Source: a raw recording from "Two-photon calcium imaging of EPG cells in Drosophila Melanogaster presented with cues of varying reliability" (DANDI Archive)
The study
The authors image EPG (head-direction, or compass) neurons in Drosophila walking on a ball, and ask how cue reliability shapes the head-direction signal and how cues are combined and learned.

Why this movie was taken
It is one recording of many, not chosen for what it shows. A head-fixed adult female (fly 64, 60D05/GCaMP7f) sees a bright stripe rotating in open loop, regardless of her turns; stripe speed, direction and position are not in the file. GCaMP7f brightens with calcium, a proxy for activity. The protocerebral bridge runs across the frame; each half maps the full circle of directions. Top: fluorescence, mean of 12 planes. Bottom: same view, rise above each pixel's 20th percentile in the clip, more smoothed; leftover brain movement also shows there. 138 frames over 0-29.88 s, about 0.22 s apart, each averaging two volumes; rigid in-plane motion correction, fixed contrast, depth lost, no spatial scale; the view may be rotated or mirrored. Ball heading (cumulative degrees): 0 at 0 s, -197 at 5 s, -207 at 10 s, -110 at 15 s, -108 at 20 s, -145 at 25 s, -61 at 27 s; nearly constant about 15-23 s; none listed after 27 s.

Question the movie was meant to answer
Where in the bridge is EPG calcium high, and does this change over time, with the fly's turning or without it?

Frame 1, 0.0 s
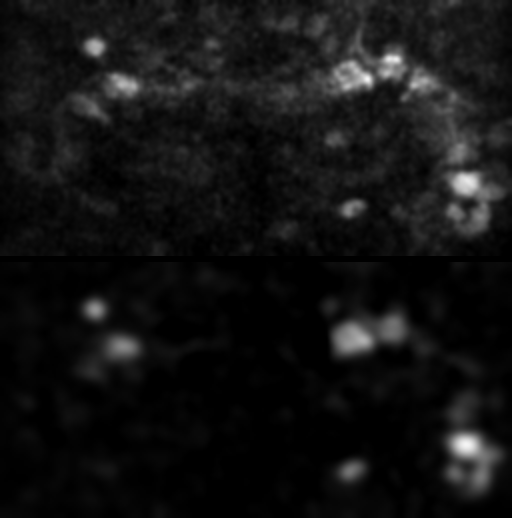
EPG neurons are the fly's compass cells. Each takes input in one wedge of the ellipsoid body and sends an axon to one glomerulus of the protocerebral bridge. In other work, local excitation and broad inhibition confine their activity to a single bump on the ring, which appears as one copy in each half of the bridge. PEN neurons shift the bump as the fly turns, while visual ring neurons inhibit EPGs in a pattern tied to visual cues. Here the stripe rotates regardless of the fly's turns, so the two inputs can disagree, and the movie can show whether the bump moves with turning or without it.

At the start, the compass appears to hold one heading. Calcium is high in two neighbouring glomeruli partway along one half of the bridge, with a third beside them less elevated above its own baseline, and in a smaller patch toward the outer part of the other half. Most glomeruli between them are dim, as expected if these are the paired copies of one bump. Compact bright bodies off the arc, and the cluster by its outer end, some with dark centres, are probably EPG somata with GCaMP-poor nuclei. One frame cannot tell whether stripe or self-motion set this position.

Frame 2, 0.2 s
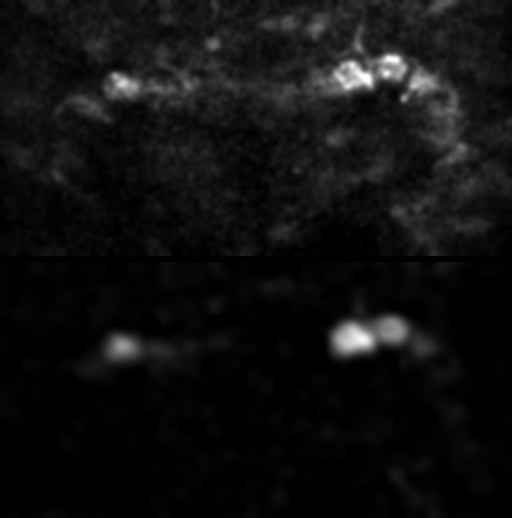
The compass holds its heading over this fifth of a second. The same two neighbouring glomeruli in one half of the bridge stay high, as does their presumed partner in the other half, and no new glomerulus takes over. The member of the pair nearer the midline looks brighter above its own baseline. This could be a real rise in EPG calcium, but the sampled depth probably changed at the same moment, so I would not read it as the bump moving.

The evidence for that is the putative somata, which disappear together on both sides of the brain and next to the bridge's outer end. GCaMP7f in silenced cells would dim toward a resting level, not take the cell outlines with it all at once. More likely the brain moved in depth or the scan was still settling. The somatic brightness at the start, including its apparent rise above baseline, should therefore not be taken as activity.

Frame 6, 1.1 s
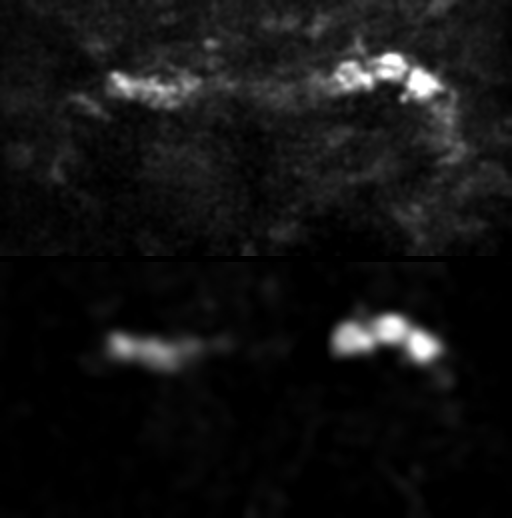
The compass has begun to rotate: EPG activity is spreading to the next heading in both copies of the map. In one half of the bridge, the outer member of the active pair rises first, then the third glomerulus beyond it climbs steeply from 0.7 s and is among the brightest by 1.1 s, while the glomerulus nearest the midline dims only slightly. In the other half, calcium spreads from the outer patch toward the midline. Both copies thus shift the same way along the bridge, as expected from its repeated map, and this stepwise recruitment is hard to explain by brain movement.

The bump looks broad because the trailing EPGs barely lose calcium over almost a second. That is probably sustained firing, since slow GCaMP7f decay alone should already have dimmed silent cells clearly. The ball has turned by -36° at 1 s, so PEN input could be driving the shift. The rotating stripe could also pull it, and without its position the two cannot be separated.

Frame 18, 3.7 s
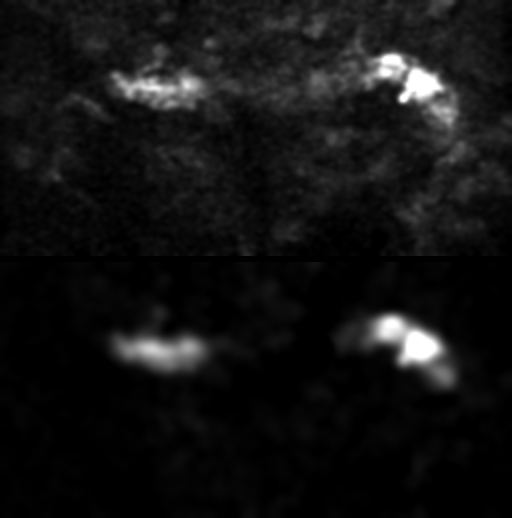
The compass keeps rotating the same way, but slowly, moving on by only about half a glomerulus (20-25°) in 2.6 s. In the half where the bump moves outward, EPGs at the trailing, midline side hold elevated calcium until about 2.4 s, then fall in steps and are nearly back to baseline by 3.7 s. The third glomerulus becomes the peak and the next one outward rises weakly, most clearly at 3.7 s. In the other half, calcium builds toward the midline while the outer end fades, so the two copies stay in register. Broad inhibition, probably including Δ7 neurons in the bridge, would silence the trailing EPGs as the leading ones gain drive.

The fly is turning steadily throughout: the ball goes from -36° at 1 s to -161° at 4 s. The bump covers only about a fifth of that angle, so the compass is not simply adding up the turn. Turning signals through PEN neurons could be weak here, or opposed or overruled by the stripe, and the direction in which this turn should push the bump is not known.

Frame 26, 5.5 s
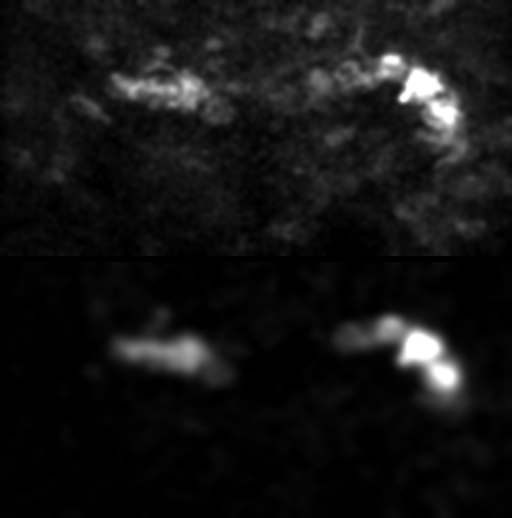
The compass is still rotating in the same direction, by about half a glomerulus (20-25°). In one half of the bridge, EPGs at the leading edge, weakly active at 3.7 s, gain calcium steadily and most steeply after 4.8 s, while those two glomeruli behind lose it gradually. The glomerulus between stays high, though it is too bright for the display to show whether it has begun to fall. In the other half, activity strengthens at the midline end and a faint patch appears beyond it by 5.5 s, so both copies advance together.

The old trailing glomerulus rises weakly until about 4.8 s, then fades. This could be incomplete inhibition, or a small depth change, since ring-like outlines sharpen nearby.

The total shift is now roughly one and a half to two glomeruli, 65-90°, against 197° of steady ball turning by 5 s. Low-gain PEN drive could explain this, as could stripe input. The ball stops turning at 5 s, yet the leading EPGs keep gaining calcium to 5.5 s, which hints at the stripe, though half a second could also be a lag in the calcium signal.

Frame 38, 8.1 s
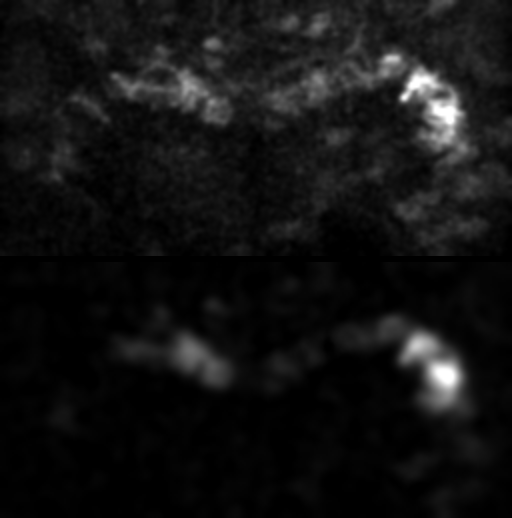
The compass stalls, slips slightly back, then takes a quick step forward. From about 5.9 to 7.4 s the trailing EPGs in both halves regain a little calcium, so the bump backs up by roughly 20-25° without any group falling silent. From about 7.6 s the trailing side fades, the third glomerulus then loses calcium, and the next one outward stays high and becomes the clear peak by 8.1 s, with its outer neighbour gaining. In the other half, calcium falls at the outer end and rises in the patch nearest the midline, so both copies move together, by about one glomerulus in 0.7 s. Recurrent excitation holding a broad bump between two neighbouring positions could produce this wavering and sudden release.

The faint rise in the midline glomeruli of the first half could be the bump beginning to wrap around the circular map, or a small depth change.

The ball does not turn between 5 and 7 s, so the backward slip is not turning-driven. It turns by only -12° between 7 and 8 s, during the forward step of about 50°. A small turn could have helped to release the bump, but stripe input or drift must supply most of the movement.

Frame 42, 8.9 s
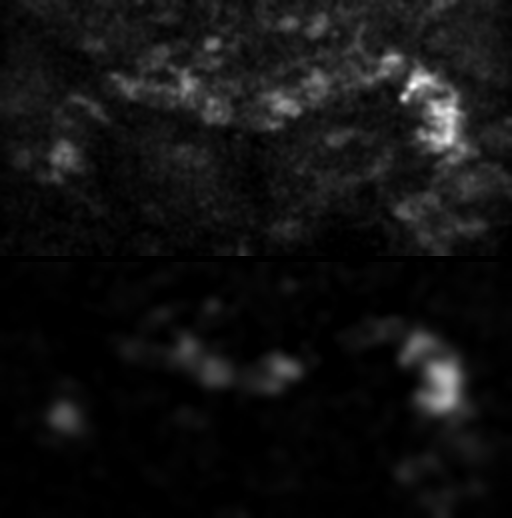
The compass is rotating through the point where its circular map is cut open, so EPG activity is reappearing at the opposite end of each half of the bridge. In the first half, the fourth glomerulus loses calcium, while its outer neighbour gains until the two are nearly equal, and from about 8.5 s EPGs at the midline end brighten too. In the other half, activity inward of the outer end fades, the glomerulus nearest the midline stays high, and what is probably the outermost glomerulus rises steadily from near baseline.

Cells at the two ends of one half serve neighbouring wedges of the ellipsoid body, so this is probably one bump on the ring, not two competing headings. The mirror-image gains at opposite ends, while glomeruli between them dim, argue against a depth change and favour the wrapping I suggested earlier.

The bump advances by roughly 50° between 8 and 9 s while the ball turns by only 6°. PEN drive can hardly account for that, so stripe-driven input is the better explanation, though drift is not excluded.

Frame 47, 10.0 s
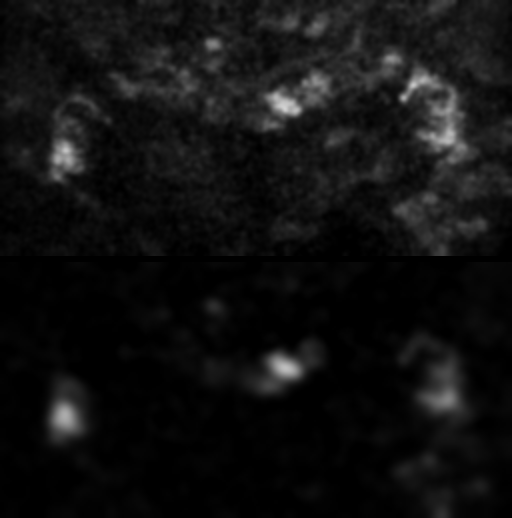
The compass has carried its bump across the cut in its map. In the first half of the bridge, the fourth glomerulus loses calcium from 8.9 s and its outer neighbour becomes the peak there, then falls sharply after 9.8 s, while EPGs at the midline end climb to become the brightest. The next cells outward from them begin to rise from about 9.6 s. In the other half, the midline glomeruli fade almost to baseline as the outermost strengthens, with a faint rise just inward of it by 10.0 s.

The outgoing end fades without activity sweeping back through the middle, supporting wrapping. The sharp late drop suggests that recurrent excitation and broad inhibition help tip activity to the newly driven cells.

Since 5 s the bump has moved by roughly three glomeruli, about 140°, while the ball's heading stayed within about 12°. This strengthens the case for stripe-driven input, though drift remains possible.

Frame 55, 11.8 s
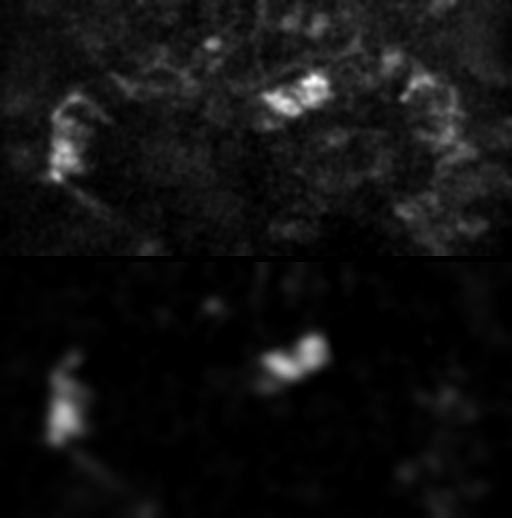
The compass finishes crossing the cut in its map and moves on in the same direction. In the first half of the bridge, EPGs at the outer end fall to near baseline, mostly by 10.9 s. The midline-end glomerulus stays high while its outward neighbour climbs from 10.7 s, steepest at the end, until the two are nearly equal. In the other half, activity stays strongest at the outermost glomerulus and spreads weakly inward. Some of that spread follows thin neurites, so a small depth change may contribute.

The bump is now about two-thirds of the way round its circuit, with its two-glomerulus peak still well short, on the midline side, of the opening pair.

The ball is nearly still until 11 s and then turns back, by +39° between 11 and 12 s. The bump does not reverse: the outward neighbour gains fastest during just this turn, after having also advanced during the opposite turn of 0-5 s. That favours stripe-driven input over PEN drive as the main cause.

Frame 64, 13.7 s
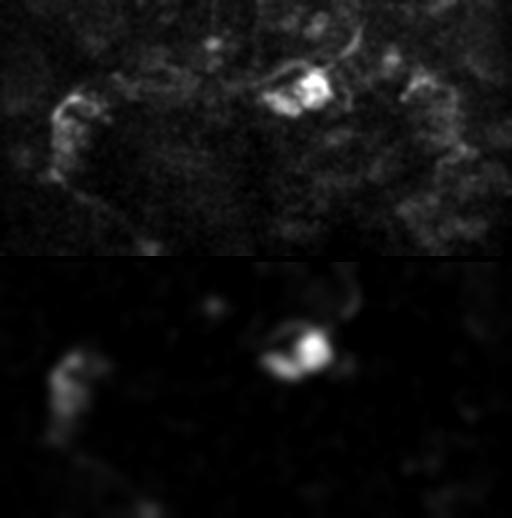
The compass keeps turning in the same direction, now gradually, as activity moves from one EPG group to its neighbour. In the first half of the bridge, the two midline-side glomeruli start nearly equal. The outer one becomes the clear peak and the inner one loses calcium, while the next glomerulus outward stays at baseline; a faint spot beside the peak is probably a neurite. In the other half, the outermost glomerulus fades steadily while activity persists inward, and a weak new patch appears further inward from about 13.1 s.

A thin process arching from the brightest glomerulus also brightens from about 13 s. It is probably a neurite of the active EPGs, so calcium may be rising along it, though a small depth change could reveal it too. Uneven depth or expression may explain why the second copy is weaker here. A turning-related EPG imbalance is unlikely, since in other work EPG activity did not differ between the bridge halves with turn direction [PMC5440168].

The bump has now covered about three-quarters of a circuit. The ball turns by about +94° from 11 to 13.7 s, opposite in sign to 0-5 s, yet the bump advances by nearly 50° as before. This favours the stripe as the main drive.

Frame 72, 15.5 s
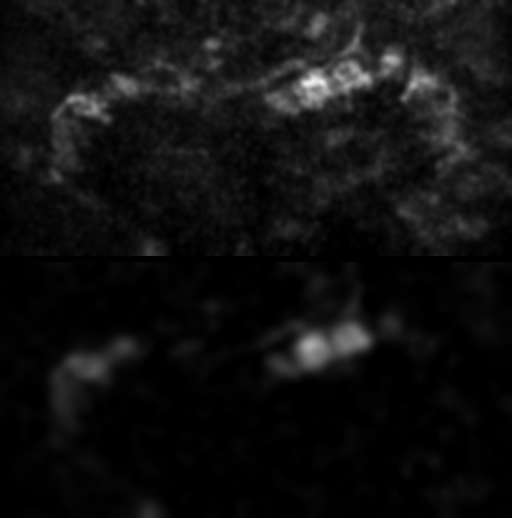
The compass holds one heading for about a second, then hops onward in the same direction. Until 14.8 s the same EPG groups stay active in both halves of the bridge, their calcium falling only slightly. By 15.3 s the next glomerulus outward in the first half rises from near baseline, and by 15.5 s it approaches the dimming peak. In the other half, activity drains from the outer side and rises in two patches nearer the midline, so both copies move together. This hold-and-hop is what recurrent excitation and broad inhibition could produce, resisting new drive until neighbouring EPGs tip over.

The newly recruited glomerulus is the inner member of the opening pair, so the bump is now about one glomerulus short of where it began, after moving roughly 300°. The ball's heading is about 110° from its start.

The ball has turned by only about 3° since 14 s, so the hop begins about a second after the last substantial turn ended. That favours stripe-driven input, with drift the main alternative.

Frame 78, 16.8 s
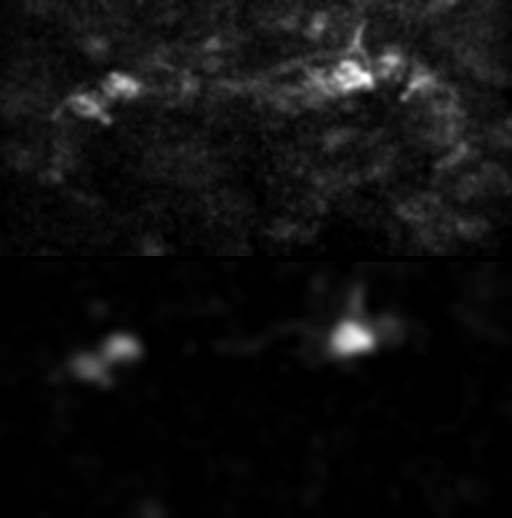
The compass moves on by just under one glomerulus while the ball is nearly still. In the first half of the bridge, EPGs in the newly recruited glomerulus gain calcium quickly until about 15.9 s, then more slowly, while the two behind fall almost to baseline by 16.8 s and a faint rise appears just outward from 16.6 s. In the other half, the outer arm fades and the inner of two neighbouring patches becomes the stronger, so both copies move together.

Heading changes by only about 1° from 15 to 17 s, so PEN turning signals can hardly be driving this. The rotating stripe, acting through ring-neuron inhibition, is the likelier cause, though spontaneous drift is not excluded.

The thin arching process dims with the trailing glomerulus while one rising from the new peak brightens, supporting neurites of the active EPGs. The bump is now within about half a glomerulus of its opening position, so a full circuit takes somewhat more than 17 s.

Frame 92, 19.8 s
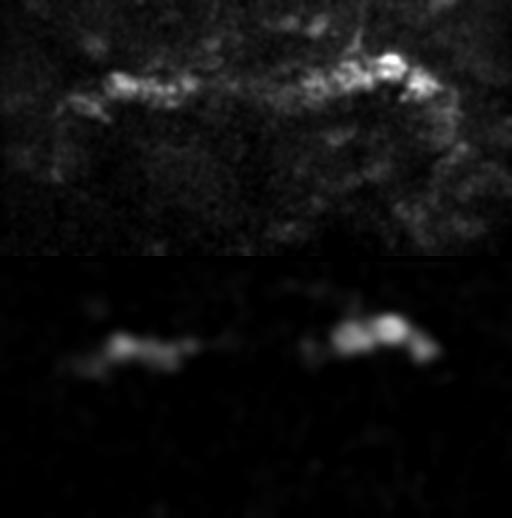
The compass completes its circuit and advances a little further with the fly almost still, but unevenly. In the first half of the bridge, EPGs in the outer member of the opening pair climb sharply by 17.9 s and share the bump with the inner member until 18.8 s, as they did at the start. From 19.0 to 19.4 s the outer member dims while the glomerulus on the midline side of the pair brightens, and the other half also backs up a little. By 19.8 s that backward spread has faded, the outer member is the peak and the third glomerulus is recruited. In the other half, activity stays on the same two patches, then spreads toward the midline by 19.8 s, so both copies make the final hop.

The backward flicker is only about 10-25° and lasts half a second, but it occurs in both halves, with opposite changes in neighbouring glomeruli, so a depth shift alone is unlikely. It could be a broad bump wavering as stripe-driven inhibition competes with recurrent excitation, before inhibition silences the trailing cells.

The opening pattern recurs at about 18 s and that of 0.7 s at about 20 s, giving roughly 18-19 s for this circuit. Heading changes by only 1° from 17 to 20 s, so turning does not drive these steps.

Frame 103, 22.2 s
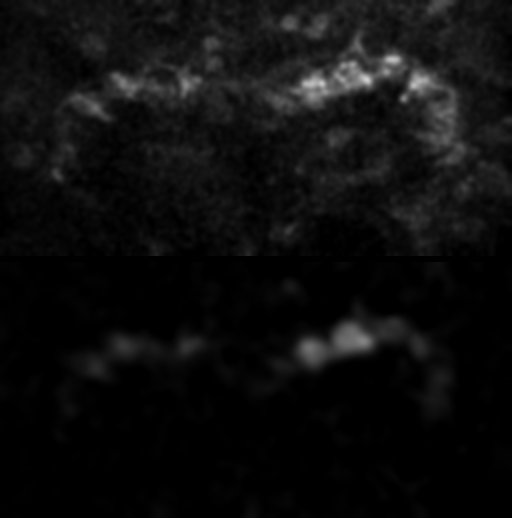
The compass weakens and reverses: its bump slides backward while the fly does not turn. In the first half of the bridge, the outer member of the opening pair holds the peak and EPGs in the third glomerulus gain calcium until about 20.3 s. From 20.9 s both decline as the glomerulus on the midline side of the pair rises, while the inner member stays high and becomes the peak by 22.2 s, a shift of a little over one glomerulus. In the other half, the bump mainly weakens and fades between two patches, shifting only slightly back, and the patch nearest the midline persists. Activity is also spread more evenly round the map, so the heading it signals is less sharply defined.

Wrapping is unlikely, because the inner member stays active throughout. Faint outer arms appear, but somata and neurites off the bridge keep nearly the same brightness, so a depth change is a poor explanation for opposite changes in neighbouring glomeruli over a second.

Ball heading stays at the same value from 20 to 22 s, so PEN turning signals are an unlikely cause. The stripe may have reversed, or its hold weakened, letting the bump drift. The brief backward flicker near 19 s may have been an early sign of this instability.

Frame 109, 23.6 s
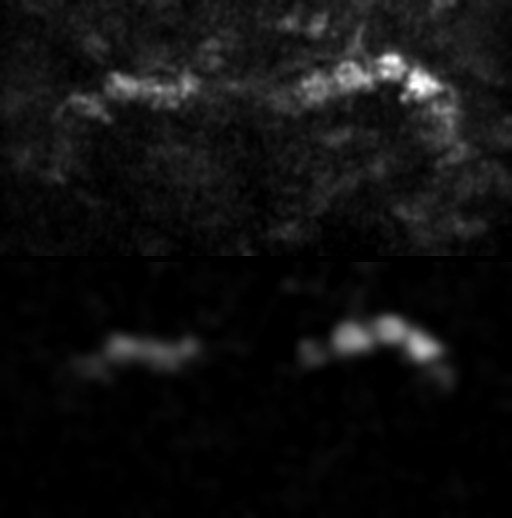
The compass reaches its weakest point, then regains strength and moves forward again, undoing the backward slide. In the first half of the bridge, the weak bump slides a little further until about 22.9 s, when the glomerulus on the midline side of the opening pair slightly exceeds the pair's inner member. From 23.1 s the outer member and the third glomerulus rise, steepest at the end, until the third is brightest at 23.6 s. The most midline of these groups falls and the inner member recovers, leaving the bump broad. In the other half, calcium fills the gap between the two main patches while the outer side fades, so both copies advance.

Ball heading is unchanged until 23 s and changes by -21° between 23 and 24 s, so the recovery coincides with renewed turning to within a second. The turn has the same sign as in 0-5 s, when the bump also moved outward, but the bump moves two to three times farther than the ball does here. PEN drive, or the higher EPG activity that accompanies faster turning in other work [PMC5440168], could therefore contribute alongside the stripe.

The dim backward excursion looks more like drift of a weakened bump than a stripe reversal, though neither is excluded.

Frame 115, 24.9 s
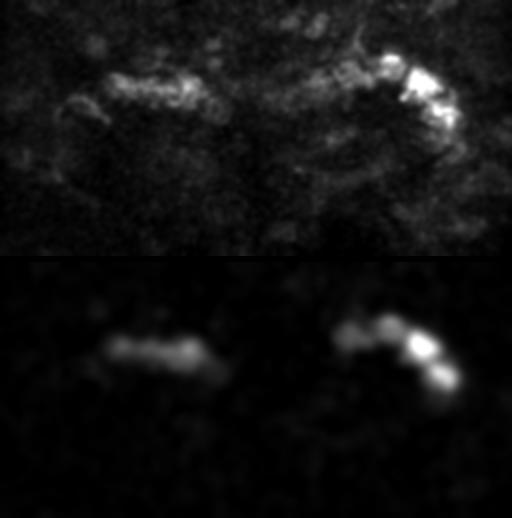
The compass keeps advancing in its usual direction by about one glomerulus, and the bump strengthens and tightens at its leading side. In the first half of the bridge, EPGs in the third glomerulus beyond the midline end of the opening pattern brighten by 23.8 s and stay highest, while those in the fourth climb steadily from near baseline to a strong second. Behind them, the opening pair declines gradually, mostly after 24.2 s, and the glomerulus on its midline side fades out. In the other half, the outer arm fades, the midline end becomes strongest and a faint patch appears beyond it from about 24.4 s. The gradual handover suggests trailing cells are inhibited as leading ones gain drive.

The ball turns by about -25° over this interval, so PEN drive could add to stripe input, although the bump moves by about 45°. The pattern now matches that of about 5.5-7.2 s, roughly 18-19 s earlier. The backward excursion therefore left no obvious lasting lag: the bump has caught up to where a steady circuit would place it, as expected if the stripe still sets its position.

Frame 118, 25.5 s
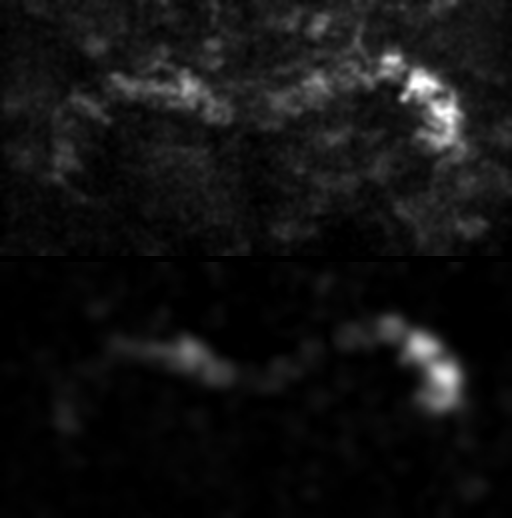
The compass reaches the cut in its circular map again and may be starting to cross it. In the first half of the bridge, EPGs at the outermost end gain calcium steadily from 25.1 s. The previous peak stays high until 25.3 s, then drops sharply, leaving its outer neighbour brightest as the trailing cells fade. In the other half, activity drains from the outer side while the glomerulus nearest the midline strengthens, so both copies advance.

Faint rises at the opposite end of each half appear only at 25.5 s. They are where wrapping should bring the bump back, as around 8.5 s, but a small depth change could reveal them too. If this is wrapping, it comes about 17 s after the first, close to the 17-19 s taken to return to earlier positions.

The ball turns by -16° from 24 to 25 s and then by +68° from 25 to 26 s. The bump advances on both sides of this reversal, so turning does not set its direction, which favours stripe input over PEN drive.

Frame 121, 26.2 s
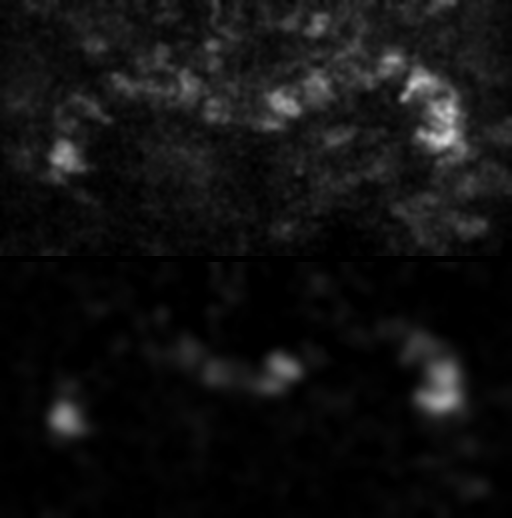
The compass is now crossing the cut in its map, confirming that the faint rises at 25.5 s were the start of wrapping. In the first half of the bridge, EPGs at the midline end gain calcium steadily. At the outer end, trailing cells fade and the previous peak drops after 25.7 s, while the outermost cells gain a little. In the other half, the outermost glomerulus climbs steeply from 25.7 s as the midline glomeruli dim, so both copies cross together. Opposite changes at the two ends of each half are hard to get from a depth shift.

Activity does not sweep back through the middle, and both ends are active at once, as expected for one bump straddling neighbouring wedges of the ring.

This is the fastest advance of the recording, about 90° between 25 and 26 s, and it coincides with a ball turn of +68°. The bump also advanced during the opposite turn of 23-25 s, so turning does not decide its direction. This turn may still have added to the stripe's pull, or the crossing may only look fast because glomeruli near the cut are dim and unevenly spaced.

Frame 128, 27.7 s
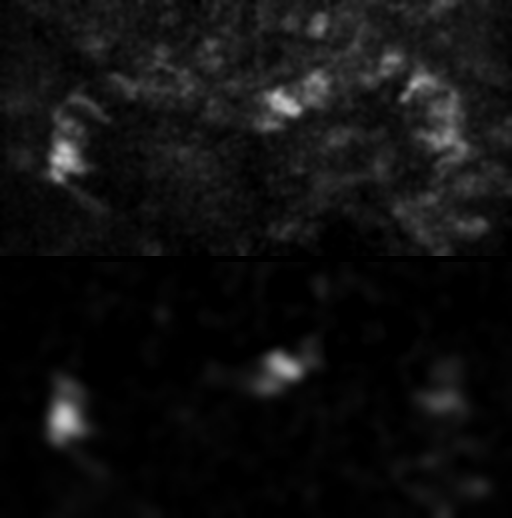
The compass completes its second crossing of the cut in its map. The handover stalls until about 26.6 s, with EPGs at both ends of the first half sharing the activity. By 27.0 s the midline-end glomerulus is stronger and the outer end has begun to drop, fading most steeply after 27.3 s. In the other half, the midline glomeruli sink to baseline as the outermost strengthens and its inward neighbour starts to rise. This stall and tip again fits recurrent excitation holding the bump until broad inhibition silences the losing side. A process leaving the outermost glomerulus also brightens, probably a neurite of the active EPGs.

The pattern matches about 10.5 s, so this circuit took roughly 17 s. The ball's turn is almost over: it slows to +16° between 26 and 27 s, while the bump goes on by about 35°. The bump has thus advanced during turns of either sign, and with little turning, which argues against PEN drive dominating and favours the stripe. No heading is available after 27 s.

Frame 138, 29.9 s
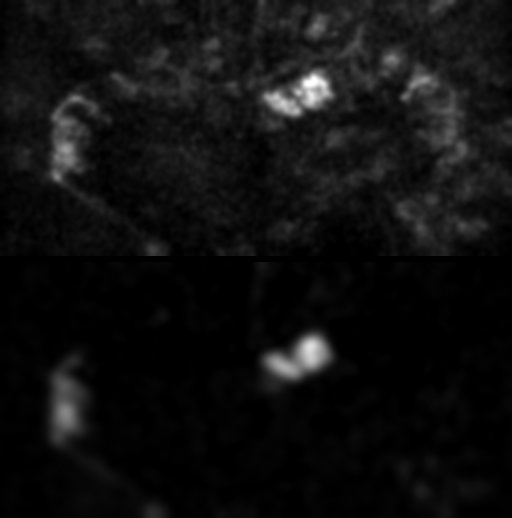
The compass clears the cut in its map and steps on in the same direction. In the first half of the bridge, EPGs at the outer end fade to near baseline by about 29.2 s, and a dim patch on the trailing, midline side also fades. The next glomerulus outward from the midline-end peak climbs from 28.1 s, nearly matches it by 29.2 s and is the brighter by 29.9 s, while the old peak dims only modestly. In the other half, the outermost glomerulus weakens as activity spreads inward, so both copies advance. This gradual handover fits leading cells gaining drive before inhibition silences trailing ones.

The process leaving the outermost glomerulus becomes visible further along even as that glomerulus dims, so a small depth change probably contributes.

The near-equal pair recalls 11.8 s, again giving roughly 17 s for this circuit. Without heading, this step cannot separate stripe from turning; the best evidence for stripe input remains the advance during 15-20 s, when the fly barely turned.

